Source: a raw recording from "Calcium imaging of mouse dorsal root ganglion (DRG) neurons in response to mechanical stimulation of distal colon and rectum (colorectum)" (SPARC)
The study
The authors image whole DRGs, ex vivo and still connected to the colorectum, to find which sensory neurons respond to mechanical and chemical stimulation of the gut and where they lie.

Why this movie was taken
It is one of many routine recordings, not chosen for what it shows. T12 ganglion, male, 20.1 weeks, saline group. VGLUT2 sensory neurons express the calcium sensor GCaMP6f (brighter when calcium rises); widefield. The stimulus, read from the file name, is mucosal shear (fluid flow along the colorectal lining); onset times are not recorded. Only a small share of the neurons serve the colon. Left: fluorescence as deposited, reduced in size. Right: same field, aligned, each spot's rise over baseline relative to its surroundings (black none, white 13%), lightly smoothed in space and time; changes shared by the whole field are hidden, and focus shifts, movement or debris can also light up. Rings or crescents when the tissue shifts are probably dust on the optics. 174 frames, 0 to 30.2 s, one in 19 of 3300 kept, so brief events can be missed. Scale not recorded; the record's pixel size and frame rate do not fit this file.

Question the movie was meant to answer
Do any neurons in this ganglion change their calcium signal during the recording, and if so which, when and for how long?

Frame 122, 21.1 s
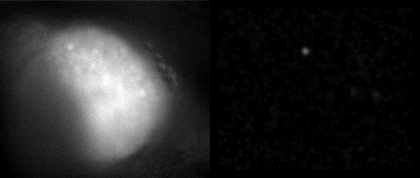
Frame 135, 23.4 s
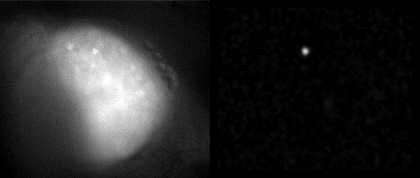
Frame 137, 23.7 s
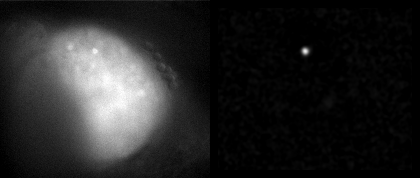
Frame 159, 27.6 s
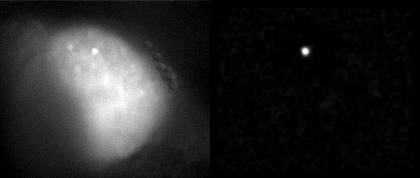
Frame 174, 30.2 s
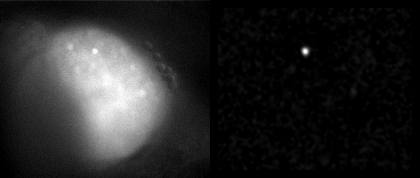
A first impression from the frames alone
One neuron accumulates calcium for about 6 s and then loses it far more slowly than its neighbours. Seen: the soma climbs almost without a dip from about 20.2 s, passes the 13% display ceiling by about 24.3 s, is nearly level at 26 to 28 s, and has lost only about a quarter to a third of its fringe signal by 30.2 s. The first and deep neurons fell with time constants near 1 s. Established: somatic GCaMP6f sums spike-evoked calcium entry, and large loads can engage stores and mitochondria that return calcium slowly. Inference: a slowly adapting afferent that keeps firing would fit, as would a short train followed by store release or mitochondrial buffering. The display ceiling hides the true peak and shape, and one event does not single out shear.

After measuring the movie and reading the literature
One sensory neuron builds and slowly loses calcium
In a recording labelled as a gut-lining flow test, one sensory neuron's calcium signal climbed in steps for about six seconds, held for about two and then fell by a third before the movie ended, most simply because the cell fired for several seconds and then fired less.

Sensory neurons of the gut report their firing through calcium in the cell body. A single spike gives a small rise lasting about a second; closer spikes add up. The question was whether one neuron in this T12 ganglion does more than add up, by holding on to its calcium unusually long. The tests that would decide this are missing: there is no spike record, no full decay, no stimulus time and no drug. What follows rests on one large event in one cell.

The event is real. One soma brightens from 20.4 s while the field stays still (shift at most 0.15 px) and the spot keeps about the same shape. Both display panels clip at the peak, so I rebuilt the trace from pixels that never clip. The signal climbs in steps, peaks near 26 s at roughly 34% over baseline, sags slightly, turns a corner at 28.3 s, and ends 31% lower. Skipping frames could hide spikes but could not make this rise.

The claim of unusually slow loss is weaker. If the cell is returning to baseline, its time constant is 4.4 s, slower than two of three other spots fitted; the margin spot is as slow. But if the cell is settling to a lower level of about 20%, the constant is 1.1 s, like the first neuron's, and the fit is better. The cell's own small event at 15.2 s does not settle it: its decay is 0.35 s with a lasting shelf, or 2.5 s without one.

The simplest reading is several seconds of summating firing that then weakens. This is inference. One measurement speaks against it: with normal clearance the plateau would need about 8-10 spikes per second at the published size of a spike, above the 5 Hz maximum cited for these afferents. Slowed clearance would remove that difficulty, as would larger spike signals in this cell. Mitochondrial or store release is untested.

In the one distension movie of the same field this cell is silent, while others ramp for many seconds. That fits a mucosal-type afferent but does not establish one. In another animal's shear movie, two of five spots hold their signal and three fall quickly, so prolonged signals are not peculiar to this cell.

The source group reports summation above 0.5 Hz and return to baseline in 1-2 s. Slower decay after longer or faster trains is published for other DRG neurons. This is one example of a known behaviour. All 3300 frames, a longer recording and an axon record would separate continued firing from slowed clearance.

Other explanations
1. Load-slowed clearance after firing stops. For: lowers the firing rate needed; longer or faster trains slow decay in other DRG neurons. Against: the zero-baseline fit is worse than a fall to a raised level, and the fast decay of the cell's own small event is not secure. 0.35 as a contributor.
2. Store release or mitochondrial return after a short train. For: plateaus in the decay phase after more than 50 spikes in one study. Against: the signal climbs in steps until 26 s and turns sharply at 28.3 s. 0.1 as main cause.
3. Indicator saturation flattening the plateau. Against: only about 34% dF/F, though out-of-focus background makes this an underestimate. 0.1 as a contributor.
4. Focus, drift, debris or display clipping. Against: shift at most 0.15 px, stable profile, unclipped pixels show the same course. 0.02.
5. Spontaneous activity or damage, not shear. For: onset times are not recorded. Against damage: the signal partly recovers. 0.15.

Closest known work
Nearest: PMC6709205 (passages opened). Ex vivo mouse DRG, GCaMP6s: decay lengthens with stimulation frequency, and more than 50 spikes can give a decay-phase plateau. Differs: slower indicator, parvalbumin neurons, electrical stimulation. Left as new: one example in a VGLUT2 thoracolumbar neuron during a gut stimulus, with its mechanism unresolved.
PMC6513768 (opened): same group and indicator, colorectal shear and distension; summation above 0.5 Hz, baseline back in 1-2 s. Differs: lumbosacral ganglia; no slow fall in the passages read.
PMC7991386 (opened): source paper; summation and transient width, thoracolumbar cells included.
PMC5898788 (passages opened): in vivo DRG GCaMP6s, single-spike decay about 0.7 s; skin afferents.

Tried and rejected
Focus or movement: rejected. Clipping as cause of the plateau: it exaggerates the flat top, but unclipped pixels show a near-plateau of about 2 s. Subsampling: skipping 18 of 19 frames cannot create a rise seen in over 50 successive frames, but can hide spikes and distort the steps and the small event's decay. Projection or averaging: spatial reduction blurs but does not create the event; the right panel's temporal smoothing was not used for the main trace. Excerpting: the end of the movie truncates the fall and limits tau. Uniquely slow cell: rejected by the margin spot. A secure tenfold slowing within this cell: rejected, because shelf-free and raised-level fits remove it. Same cell in the distension movie: no response (noise SD 0.5%; field correlation 0.99, shift 0.15 px), while the measurement detects other cells there. Literature searches for mitochondrial plateaus found no direct match.

